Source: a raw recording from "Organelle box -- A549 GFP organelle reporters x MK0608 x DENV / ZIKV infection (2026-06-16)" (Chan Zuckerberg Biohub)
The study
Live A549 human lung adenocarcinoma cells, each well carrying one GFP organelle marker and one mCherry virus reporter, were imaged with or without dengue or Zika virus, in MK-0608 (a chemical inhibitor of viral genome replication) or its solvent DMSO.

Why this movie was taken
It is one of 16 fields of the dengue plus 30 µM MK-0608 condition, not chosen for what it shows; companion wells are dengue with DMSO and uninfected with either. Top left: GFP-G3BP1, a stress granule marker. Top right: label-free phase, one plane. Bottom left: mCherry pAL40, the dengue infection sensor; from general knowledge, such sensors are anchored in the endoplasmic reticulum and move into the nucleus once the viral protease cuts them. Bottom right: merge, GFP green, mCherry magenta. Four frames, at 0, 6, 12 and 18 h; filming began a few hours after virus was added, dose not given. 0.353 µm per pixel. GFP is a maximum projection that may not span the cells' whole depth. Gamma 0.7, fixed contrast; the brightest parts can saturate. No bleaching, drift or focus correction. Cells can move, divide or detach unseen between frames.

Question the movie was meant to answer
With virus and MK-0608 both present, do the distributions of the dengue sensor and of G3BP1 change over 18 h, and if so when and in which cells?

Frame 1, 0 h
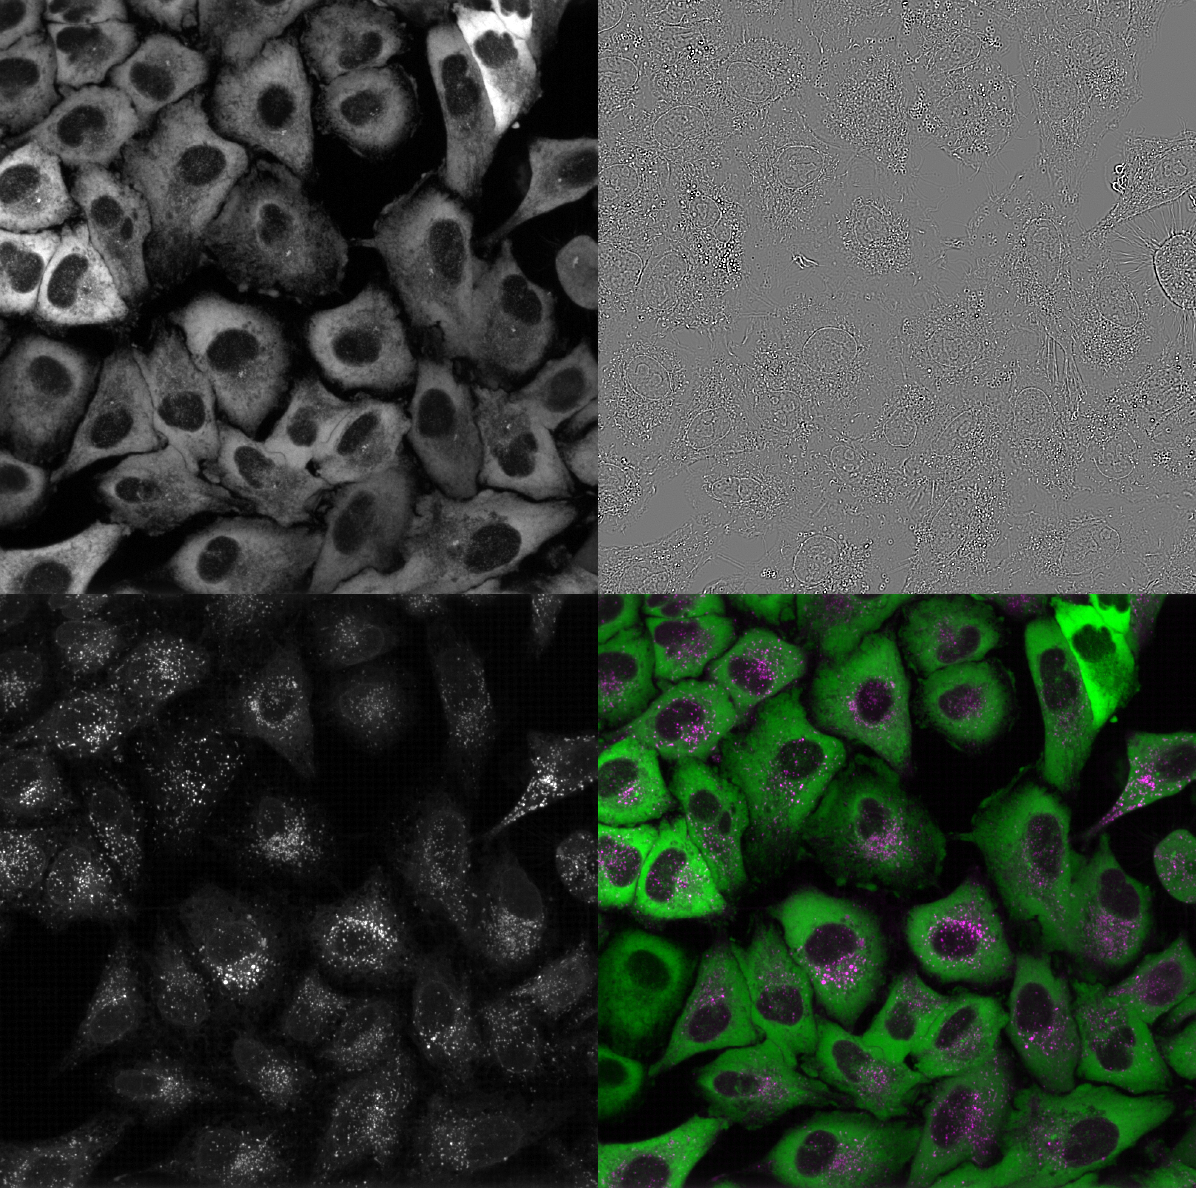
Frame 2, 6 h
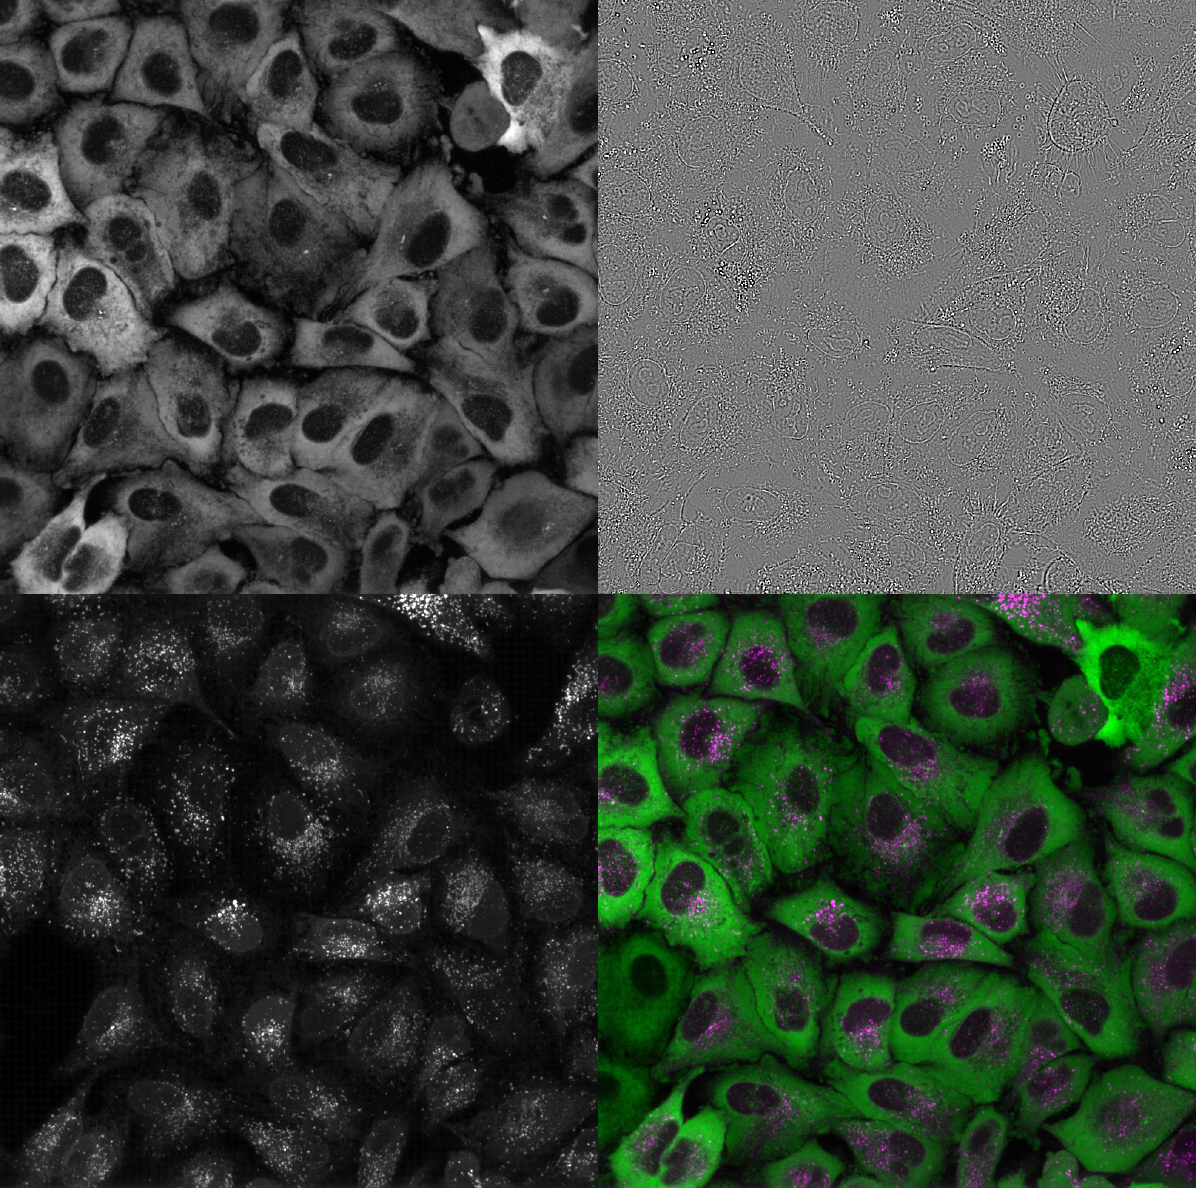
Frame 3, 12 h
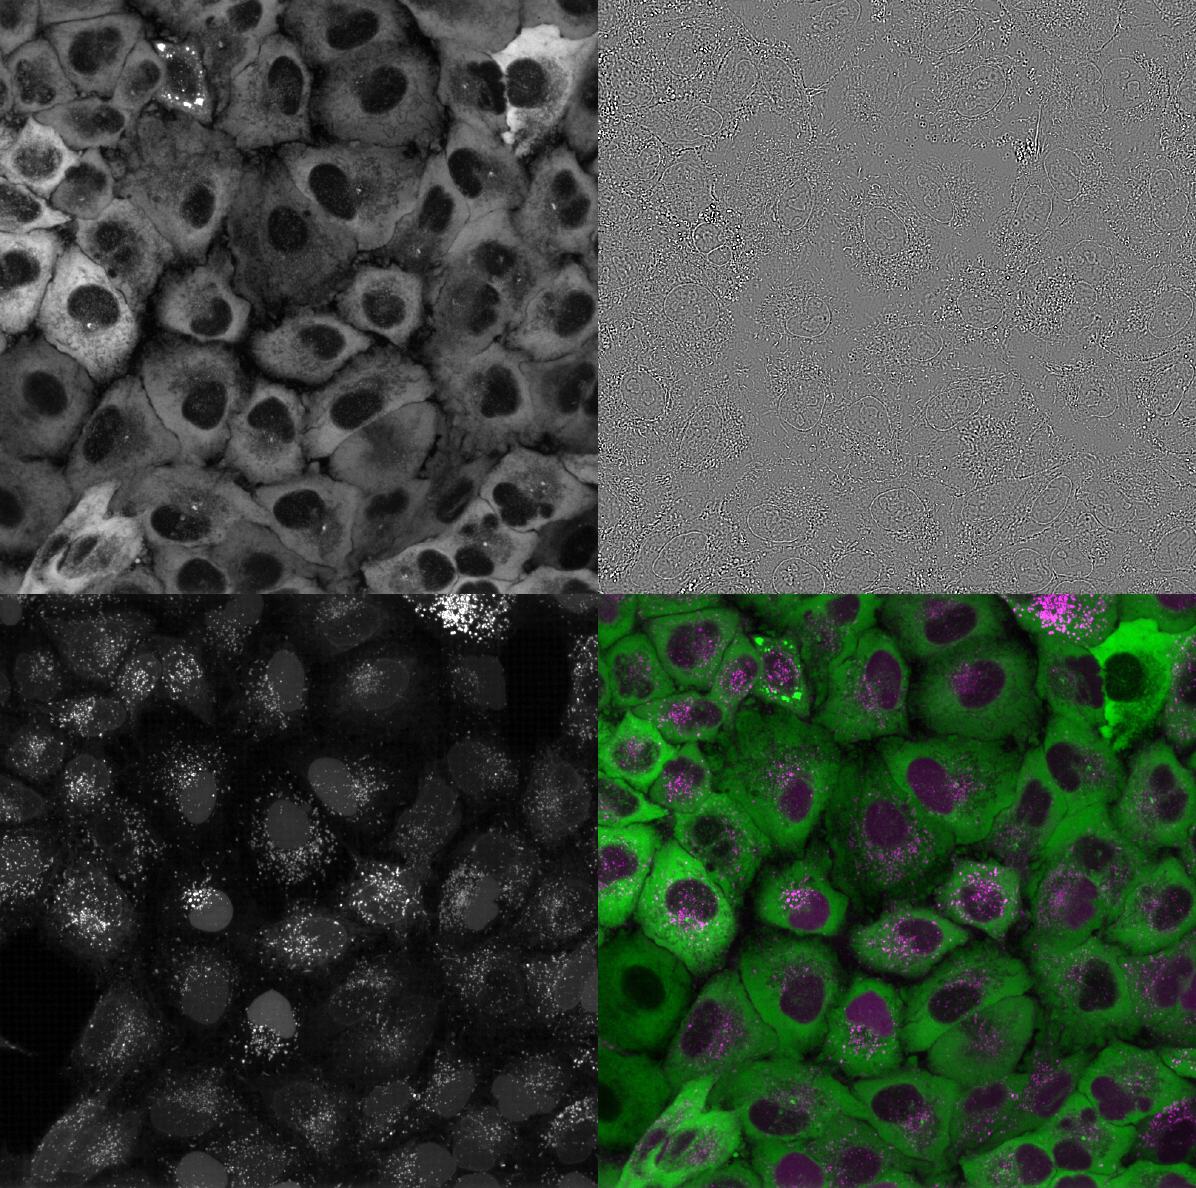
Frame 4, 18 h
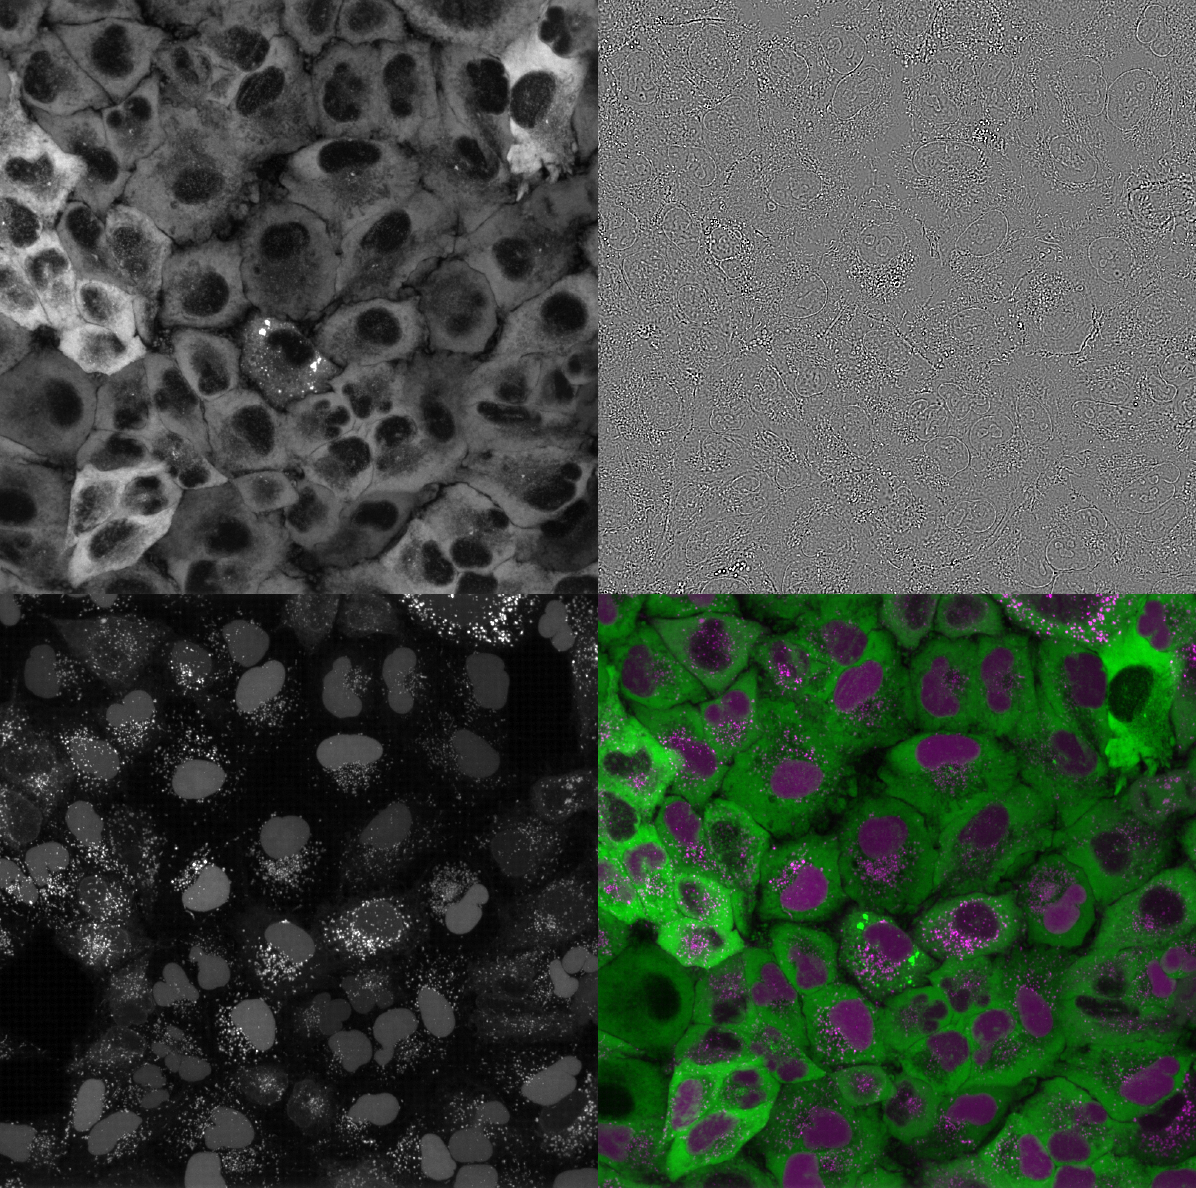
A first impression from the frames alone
Two possible sister cells reach opposite states: one with released sensor and G3BP1 clumps, the other with most sensor signal still in puncta. Seen: at 0 h one heavily punctate cell lies near this site. At 6 h and 12 h two neighbouring punctate cells are there, both with dispersed G3BP1. At 18 h one of them has a filled nucleus and large peripheral G3BP1 clumps, while its partner has dense puncta and only a weakly filled nucleus. Inference: the pair may be daughters of the one 0 h cell, which would share viral exposure and reporter background up to division. If so, their divergence points to uneven partition of viral RNA or replication sites, or to a chance threshold in protease build-up, rather than to inherited sensor level. The 6 h gaps make the lineage provisional. The clumps formed between 12 and 18 h, if the cell is traced correctly.

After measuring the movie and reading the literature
Two neighbouring infected cells change at different times
In one pair of neighbouring, probably sister, infected cells, nuclear sensor brightness was about equal at 6 and 12 h, but at 18 h one nucleus was about 1.7 times brighter and that cell alone had stress-granule-like clumps; such a brightness gap is common between neighbours.

The deciding tests are missing: the division was not filmed, there are no frames after 18 h, and no viral RNA or protein is imaged. The finding is one pair.

One cell full of sensor puncta at 0 h is replaced by two smaller ones at 6 h. Their outlined areas add up to the first cell's (830 against 800 µm2), as does total GFP (1.24M against 1.23M), and surrounding cells can be matched to their own 0 h positions. They are probably sisters.

Absolute nuclear sensor signal was similar at 6 h (61 and 59) and 12 h (73 and 73). At 18 h it was 151 on the left and 87 on the right, a gap that survives changes of radius and percentile. Only the left cell then carried large G3BP1 clumps, 16% of its GFP. Nucleus-to-cytoplasm ratios, less reliable here, put the left cell ahead from 6 h, so an early difference is not ruled out.

'Opposite states' is too strong: 36% of 172 neighbour pairs in three fields differed as much. Puncta do not mark held-back sensor: the left cell's did not decline as its nucleus filled, and uninfected cells have them.

Staggered timing is the best reading, at about 65%. Against it, the right cell went from above the field median at 12 h (73 against 56) to below it at 18 h (87 against 100), so it slowed and may never fill. Of three pairs caught dividing elsewhere in the well with usable 18 h values, none differed as much (52/59, 177/191, 73/59); a bridge-linked fourth differed modestly at 12 h (26/38). Uneven inheritance of viral material stays possible without direct support.

Release goes with infection: at 12 h nuclei above 100 were 54% in one dengue-DMSO field, 8-22% in three dengue-drug fields and none in one uninfected drug field.

Clumps are rare in this well: three clump cells by eye against about 83 filled nuclei in three fields at 18 h. Eight hand-picked clump cells all had raised nuclear values, though one is confounded by overlying puncta. One cell's clumps at 12 h had no counterpart at that site at 18 h. None were seen in the uninfected field.

Projection can distort nuclear values where puncta overlap, and could hide clumps outside its depth; it is unlikely to create the 18 h gap.

Timing of dengue sensor translocation in individual cells is published (PMC9640912), as is single-cell onset in A549 (PMC4697809). New here is only a provisional sister pair; limited searches found no such report.

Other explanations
1. Uneven partition of viral RNA or replication sites: about 12%. For: probable sisters; L led by nucleus/cytoplasm ratio from 6 h; R lagged the field. Against: equal absolute nuclear brightness at 6 and 12 h; nothing viral is imaged. R's larger share of puncta does not bear on it, as puncta are not viral material.
2. Unrelated neighbours: about 20%, overlapping the timing account. For: no mitosis filmed in a 6 h gap; the three visibly dividing pairs with 18 h values were more alike. Against: conserved area and GFP, nearby 0 h cells matched to their own 6 h positions by eye.
3. L and R swapped between 12 and 18 h: under 10%. R has more puncta throughout (147/188/223k vs 109/144/142k) and left-right order is kept. The divergence would remain.
4. Artefact. Projection or puncta overlap can distort nuclear values at 6-12 h, and does at 12 h (medians). It is unlikely (under 5%) to make the 18 h gap, which is uniform over the nucleus at all percentiles and radii. GFP projection may miss clumps outside its depth in R; 6 h sampling may miss short-lived clumps in either. Display saturation makes clump intensity a lower bound. Focus change is not excluded for absolute values.
5. Clumps strictly follow release: unsettled. Eight hand-picked clump cells including L had nuclear values of 106-233, so raised nuclear signal often accompanies clumps. One of the eight (D3_6, 182,80 at 12 h, value 106) has puncta over its nucleus and by eye looks less filled than its clump-free partner (77); number and eye disagree. Release is not sufficient: 3 clump cells by eye against about 83 detected nuclei above 100 in three D3 fields at 18 h.

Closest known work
Nearest: PMC9640912 (passages opened): ER-anchored, protease-cleaved reporter in U2OS. Same: nuclear translocation in dengue-infected and not mock cells, with time to half-maximum for each of 23 cells (Fig. 7C-D by caption, not seen). Differs: no sister pairs or G3BP1 in the passages read, no inhibitor there. Left as new: one provisional sister pair, under MK-0608, with G3BP1 followed alongside.
PMC4697809 (passages opened): live A549 dengue reporter with single-cell onset times (Fig. 5 by caption). Differs: replication reporter and interferon response; no sister comparison in the passages found.
PMC5225315 (passages opened): no granules by eIF3B in dengue-infected Huh7, and cites earlier work with few, sporadically oscillating granules. Differs: cell line, marker, no lineage.
PMC8100109, PMC8402812 (abstract openings only): variability of infection between single cells. PMC6418128 (abstract opening only): uninfected sister cells have correlated transcription.
Two searches on sister-cell infection outcome or partition of viral material found nothing matching: weak evidence of absence.

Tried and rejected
- Automatic clump counting flagged normal perinuclear spots, including in B3, and its first version split L's clumps into two groups. Clump cells were judged by eye from tiles, so no rate is claimed.
- Phase correlation on the phase panel gave implausible shifts; fluorescence panels gave about 16 px or less.
- Nucleus/cytoplasm ratios depend on the cytoplasm sampled; both versions are reported since they disagree with the absolute values before 18 h.
- A C3 two-nucleus pair was not used: its lower cell looks mitotic at 12 h and the link to 18 h is unclear.
- A second candidate concordant pair in D3_6 (18 h 255 vs 212) was not counted: its origin is a guess.
- A3 (uninfected DMSO) was not opened. A full tracked sister-versus-neighbour test was not run; 6 h gaps make links unreliable.

